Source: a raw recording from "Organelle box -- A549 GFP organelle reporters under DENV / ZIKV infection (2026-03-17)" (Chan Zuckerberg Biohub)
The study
Live A549 human lung adenocarcinoma cells, each well carrying one GFP-tagged organelle marker, were imaged in 3D every 6 hours on a spinning-disk confocal, in two uninfected wells, one dengue-infected well and one Zika-infected well per marker.

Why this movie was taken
It is one of 9 fields from the Zika well (D5) for G3BP1, in a collection made to follow organelle markers during infection; dengue (C5) and uninfected (A5, B5) fields serve for comparison. It was not chosen for what it shows and may be uneventful. Left: GFP-tagged G3BP1, a marker for stress granules, as a maximum projection that may not span the cells' whole depth (gamma 0.7, fixed contrast; the brightest parts can saturate). Right: label-free phase, one plane, reconstructed from brightfield. Five frames, at 0, 6, 12, 18 and 24 h after the first; filming began a few hours after virus was added, dose not given. 0.353 µm per pixel. No channel reports which cells are infected. Cells can move, divide or detach unseen between frames. Bleaching, drift and focus are uncorrected. Fields of one well may overlap and are not independent replicates.

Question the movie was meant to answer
Does the distribution or brightness of GFP-G3BP1, or the cells' appearance in phase, change over 24 h in the Zika-infected well, and if so, when and in which cells?

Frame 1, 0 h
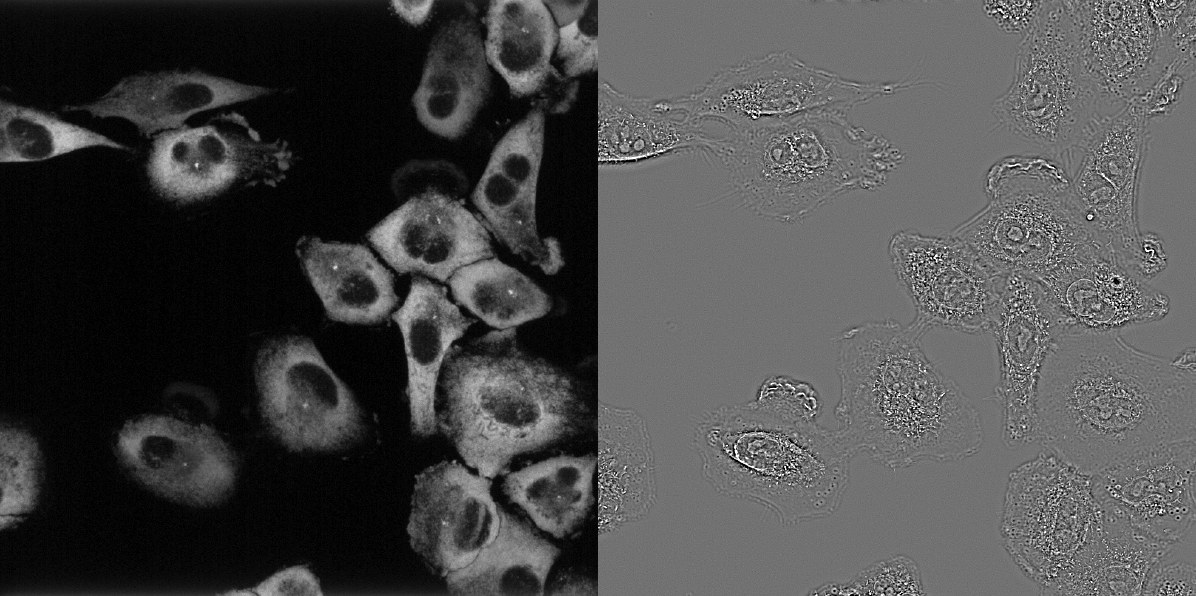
G3BP1 is a cytoplasmic RNA-binding protein. In unstressed cells it stays dispersed, but when translation initiation stalls, for example after eIF2α phosphorylation, mRNAs released from ribosomes bind it and drive its condensation into stress granules. Zika virus translates and copies its RNA genome at remodelled ER membranes, and its double-stranded RNA can activate PKR, which phosphorylates eIF2α. In other work, however, Zika often blocks granule assembly and co-opts G3BP1 to support its replication, so granules, no granules or a redistribution near the nucleus are all plausible outcomes here.

These A549 cells currently look largely unstressed. G3BP1 fills the cytoplasm and is mostly excluded from the nuclei, and in one large spread cell curved perinuclear gaps in it probably mark organelles that exclude the protein. Many cells carry one or a few tiny bright foci close to the nucleus, too few and too small for a typical stress granule response; they could be minor RNP assemblies or accumulation near the centrosome, which this marker cannot resolve. Phase shows well-spread, attached cells, several pushing out ruffled lamellae that hold little G3BP1. Expression varies between cells, and neither channel reveals who is infected. Virus is already present, so this is an early reference rather than a true uninfected baseline.

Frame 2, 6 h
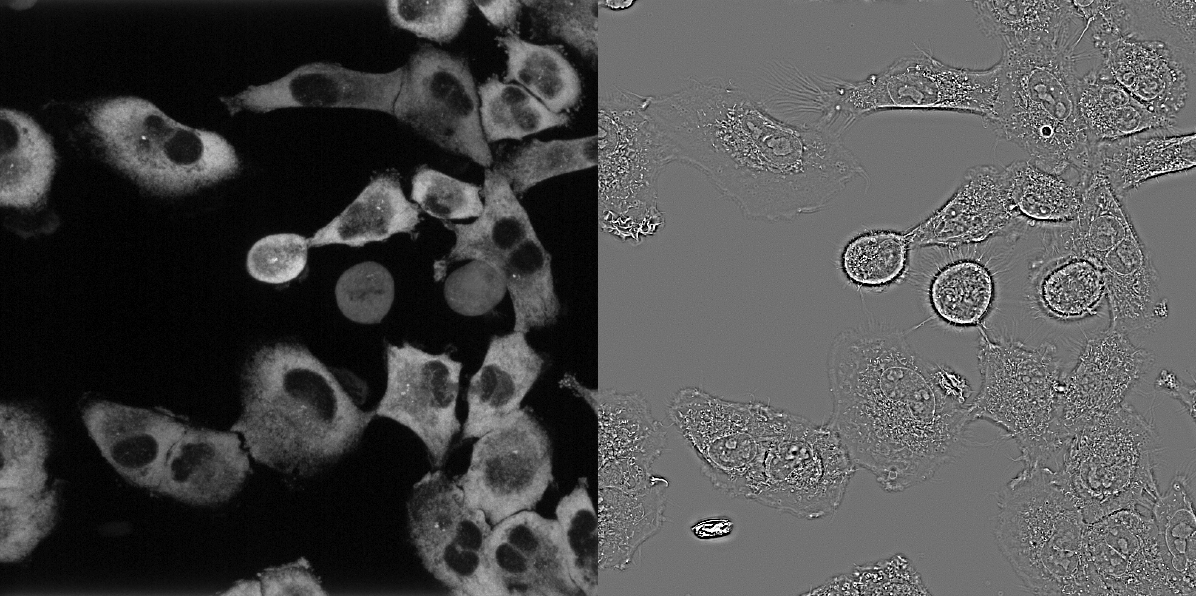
The population is still dividing and crawling, with no stress granule response. Two cells have rounded up and lost their distinct nuclear shadows. In one, G3BP1 fills the cell except for a dark bar across its middle, which is most likely a metaphase plate: the nuclear envelope has broken down, and condensed chromosomes exclude the protein. The other is probably mitotic too, though no plate is resolved. Fine retraction fibres in phase still tether these cells to the substrate. They look dimmer than their neighbours, perhaps because G3BP1 is diluted into the former nuclear space, or simply because expression is lower.

A third, brighter round cell is joined to a spread neighbour by a thin process. It could be a late daughter or a cell retracting, and one frame cannot separate these.

The central cluster has rearranged, so most cells cannot be matched confidently. Small perinuclear foci persist without clear growth or spread. Zika could be absent from these cells, still early, or suppressing granules; these frames cannot tell.

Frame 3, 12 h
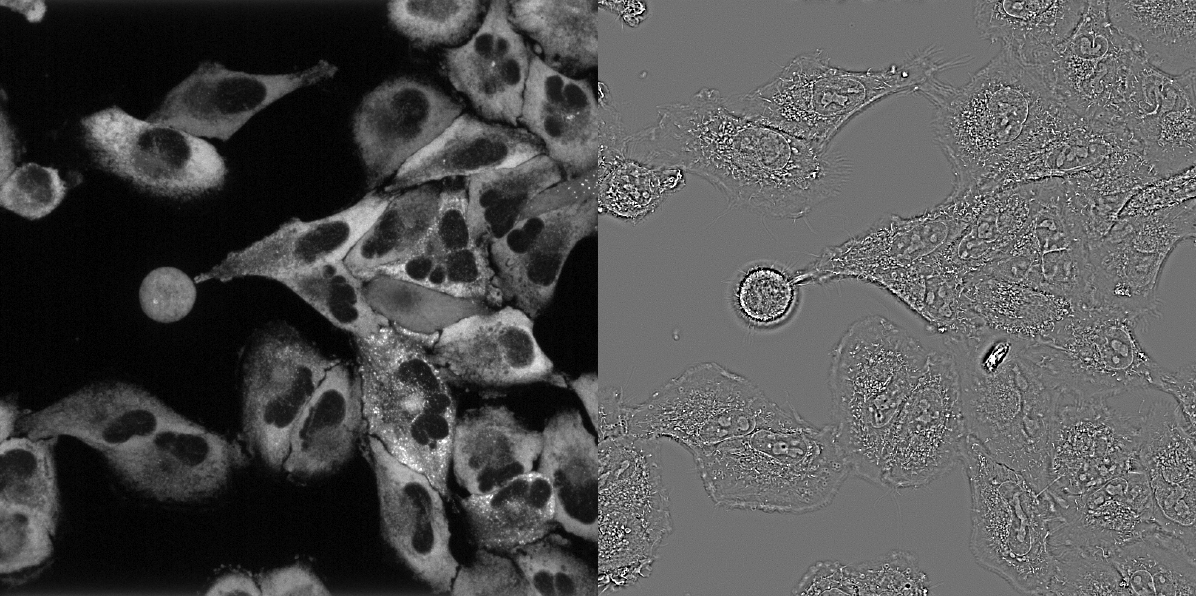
A stress-granule-like response has appeared, but only in a minority of cells. In one large spread cell of the central cluster, G3BP1 has condensed into many small puncta throughout the cytoplasm, with a brighter patch beside its lobed nuclei. A multinucleate cell nearby, one lower in the cluster and a thin one at the cluster's outer edge show fewer. Most immediate neighbours stay diffuse, so the trigger acts cell by cell, unlike a well-wide stress. PKR sensing Zika RNA, phosphorylating eIF2α and stalling translation, would explain this. Division-related or other stress could too, since no infection marker identifies these cells, and a giant multinucleate cell in an uninfected well also showed fine puncta in one frame.

Many nuclei look lobed or split into several bodies. Zika replication compartments can bend the nucleus into a bean shape in other work (PMC8699624), but lobed and multiple nuclei are common in the uninfected wells too, so they are probably a feature of these cells rather than a sign of infection.

The two dim rounded cells are gone from their places, probably having divided and respread. A round cell without a nuclear shadow, probably mitotic, is tethered to the cluster's tip; it could be newly rounded or the bright tethered cell seen earlier.

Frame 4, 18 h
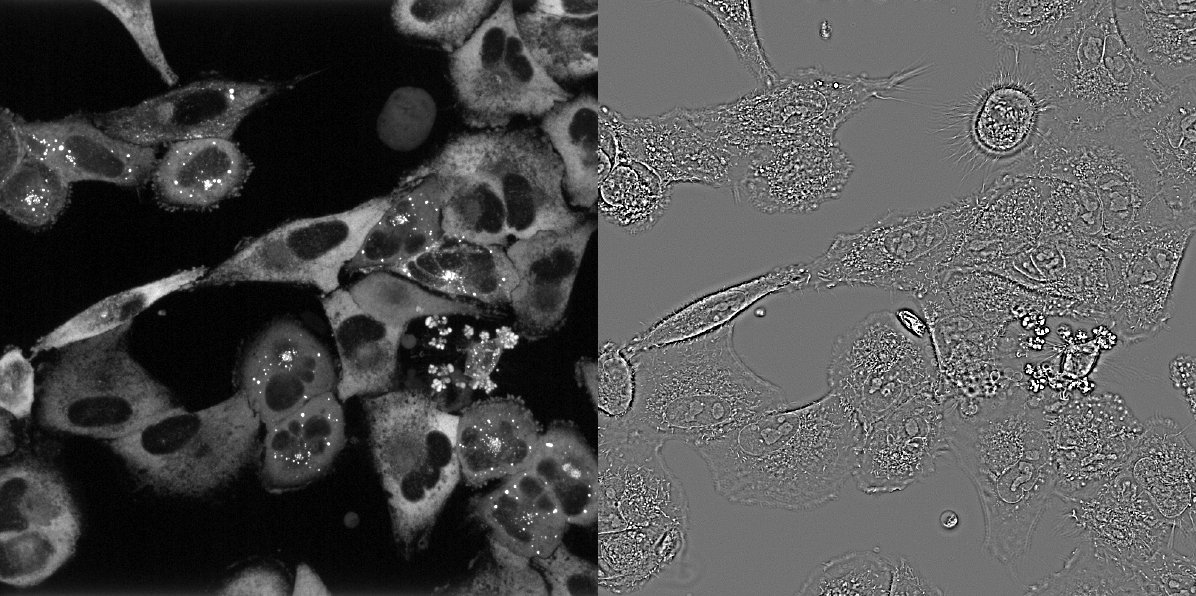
The stress-granule-like response has spread to many more cells and become brighter and more discrete. In perhaps a dozen cells, G3BP1 now forms compact bodies, mostly about 1 µm across or less, often with a tight cluster beside the nucleus and others scattered outward. The upper left group, diffuse at 12 h, now has four granular cells, and the pair below the cluster, at most faintly grainy in one partner before, is clearly granular, so much of this onset took under six hours. In the pair and one cluster cell that can be followed, the diffuse signal has not clearly fallen, so condensates need not have drained much of the soluble pool. The juxtanuclear clusters may reflect transport toward the centrosome or proximity to Zika replication sites.

Diffuse cells still sit directly against granular ones, which suits asynchronous infection. PKR-driven stress granules are one reading. In A549 cells double-stranded RNA can instead activate RNase L, which makes small, round G3BP1 bodies without PKR (PMC7008361), and this marker cannot separate the two.

One cell at the cluster's lower edge has fragmented into bright blebs, suggesting apoptosis. The large cell with the most puncta at 12 h can no longer be found, nor can a diffuse neighbour; either could be this remnant. Division apparently continues: a dim round cell is probably mitotic, and two bright, diffuse cells joined end to end near the cluster's tip are probably daughters of the round cell tethered there.

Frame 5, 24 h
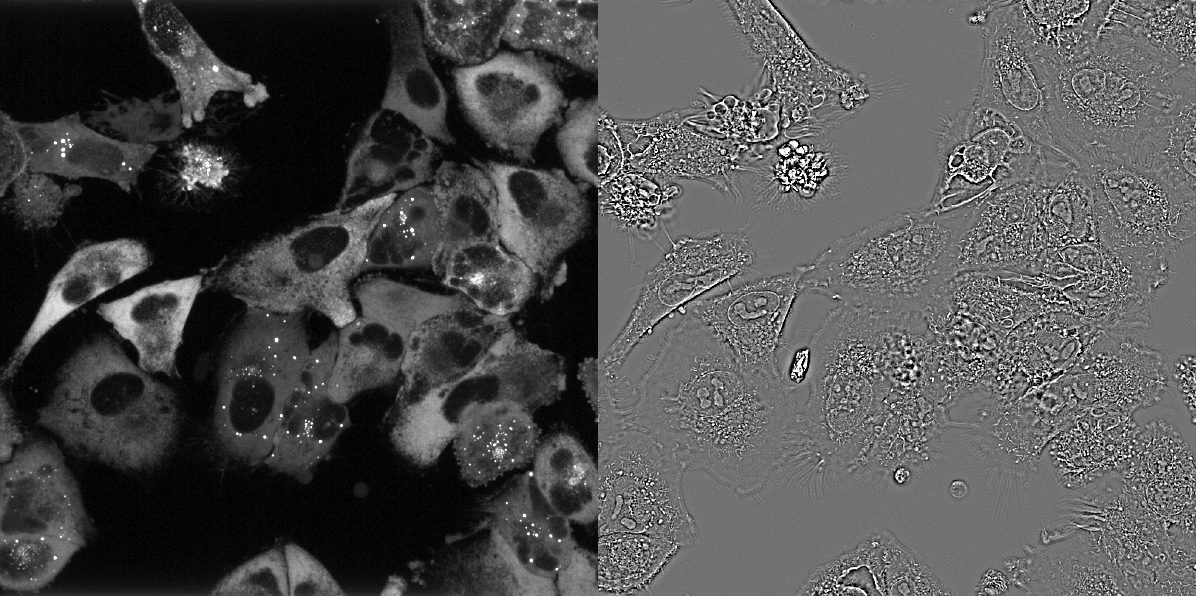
The stress-granule-like response persists and has recruited a few more cells, while some responding cells now appear to be dying. The round granular cell in the upper left group has probably become the shrunken, blebbed body near its old position, still containing bright G3BP1 foci among retraction fibres. Another granular cell there has contracted and dimmed. Granules therefore probably preceded collapse in these cells, though this does not show they caused it.

Two cells now contain large G3BP1-free vacuoles. The one in the upper left group is probably the spread cell that held granules at 18 h; its signal is now faint and no bright bodies remain, so granules can be lost as a cell fails. The other, above the central cluster, holds no obvious granules and cannot be traced back. Zika causes cytoplasmic vacuolation with ER dilatation in other work (PMC7508361), but this marker cannot identify these membranes.

Two touching cells at lower left, diffuse at 18 h, have gained foci, as have cells along the upper edge, so onset remains asynchronous. Some of the brightest cells stay diffuse, arguing that high GFP-G3BP1 expression alone does not drive condensation. The 18 h apoptotic remnant has gone, and neighbours occupy its space. Two uninfected fields, one per well, show no comparable granules or vacuoles over the same 24 h, whereas other Zika fields and a dengue field do. This ties the response to the infected wells, but not specifically to Zika, nor to infection of these particular cells.

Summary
G3BP1 is diffuse while mRNAs are being translated and condenses into stress granules when initiation stalls and exposed mRNA accumulates. At 0 and 6 h these A549 cells kept it dispersed in the cytoplasm, apart from small foci near the nucleus that uninfected cells also carry, while cells crawled and rounded for probable division. By 12 h a few cells, mostly in the central cluster, had formed many fine puncta. By 18 h perhaps a dozen cells held compact, bright G3BP1 bodies, often clustered beside the nucleus. At 24 h granules persisted and further cells had joined, yet many neighbours stayed diffuse. One cell had fragmented by 18 h. By 24 h a granular cell had probably collapsed and two cells held large vacuoles that excluded G3BP1; one of these had probably been granular at 18 h and had lost its granules. The staggered, cell-by-cell onset suits asynchronous Zika infection. Double-stranded RNA acting through PKR and eIF2α, or through RNase L, could produce such bodies, but none of these was measured.

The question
Largely answered for this field. G3BP1 distribution clearly changes: it is diffuse at 0 and 6 h, punctate in a few cells at 12 h, and in compact granules in many more at 18 and 24 h. Three other things set the context. Two uninfected fields, one from each well, show no such change. Two other Zika fields follow the same course. One dengue field gains granules too, first clearly at 18 h. The response therefore goes with the infected wells but is not unique to Zika, and with one well per virus a well effect cannot be excluded. Diffuse signal did not clearly fall by 18 h in the few cells that could be followed into the granular state, and overall brightness also drifts down in an uninfected field, so no brightness trend can be claimed. Phase shows blebbing death at 18 h, then vacuolation and further collapse at 24 h. Whether the responding cells are the infected ones is unknown and needs an infection marker. One field cannot give the well's response rate.

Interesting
1. The large cell below the cluster at 6 h is replaced by a pair by 12 h, and both partners are clearly granular at 18 h. They may be sisters that inherited the same infection or stress state. Confidence is low to moderate: the division was not seen, a neighbour could have crawled in, and the upper left group also turned granular together in the same interval. Faster imaging with a Zika reporter could test whether sisters respond together more often than unrelated neighbours.

2. Granules are common at 18 and 24 h, although Zika often suppresses them; in one A549 study only 10% of Zika-infected cells held stress granules at 24 h (PMC10830107). Virus may fail to block assembly here, tagged G3BP1 may favour condensation, or the small round bodies may be RNase L-dependent bodies, which form in A549 cells without PKR (PMC7008361). Their persistence is clear, but their identity and cause are not. Staining for envelope protein, double-stranded RNA, phospho-eIF2α and TIA1, which is less enriched in RNase L bodies, with PKR and RNase L knockouts, would help.

3. Many nuclei look lobed or multiple, in both diffuse and granular cells. Zika replication compartments can indent nuclei, but uninfected cells of this set show lobed and multiple nuclei as well, so confidence in a link to infection is very low. Blind scoring of nuclear shape against the uninfected wells, with lamin and NS4B staining, would show whether infection adds anything.

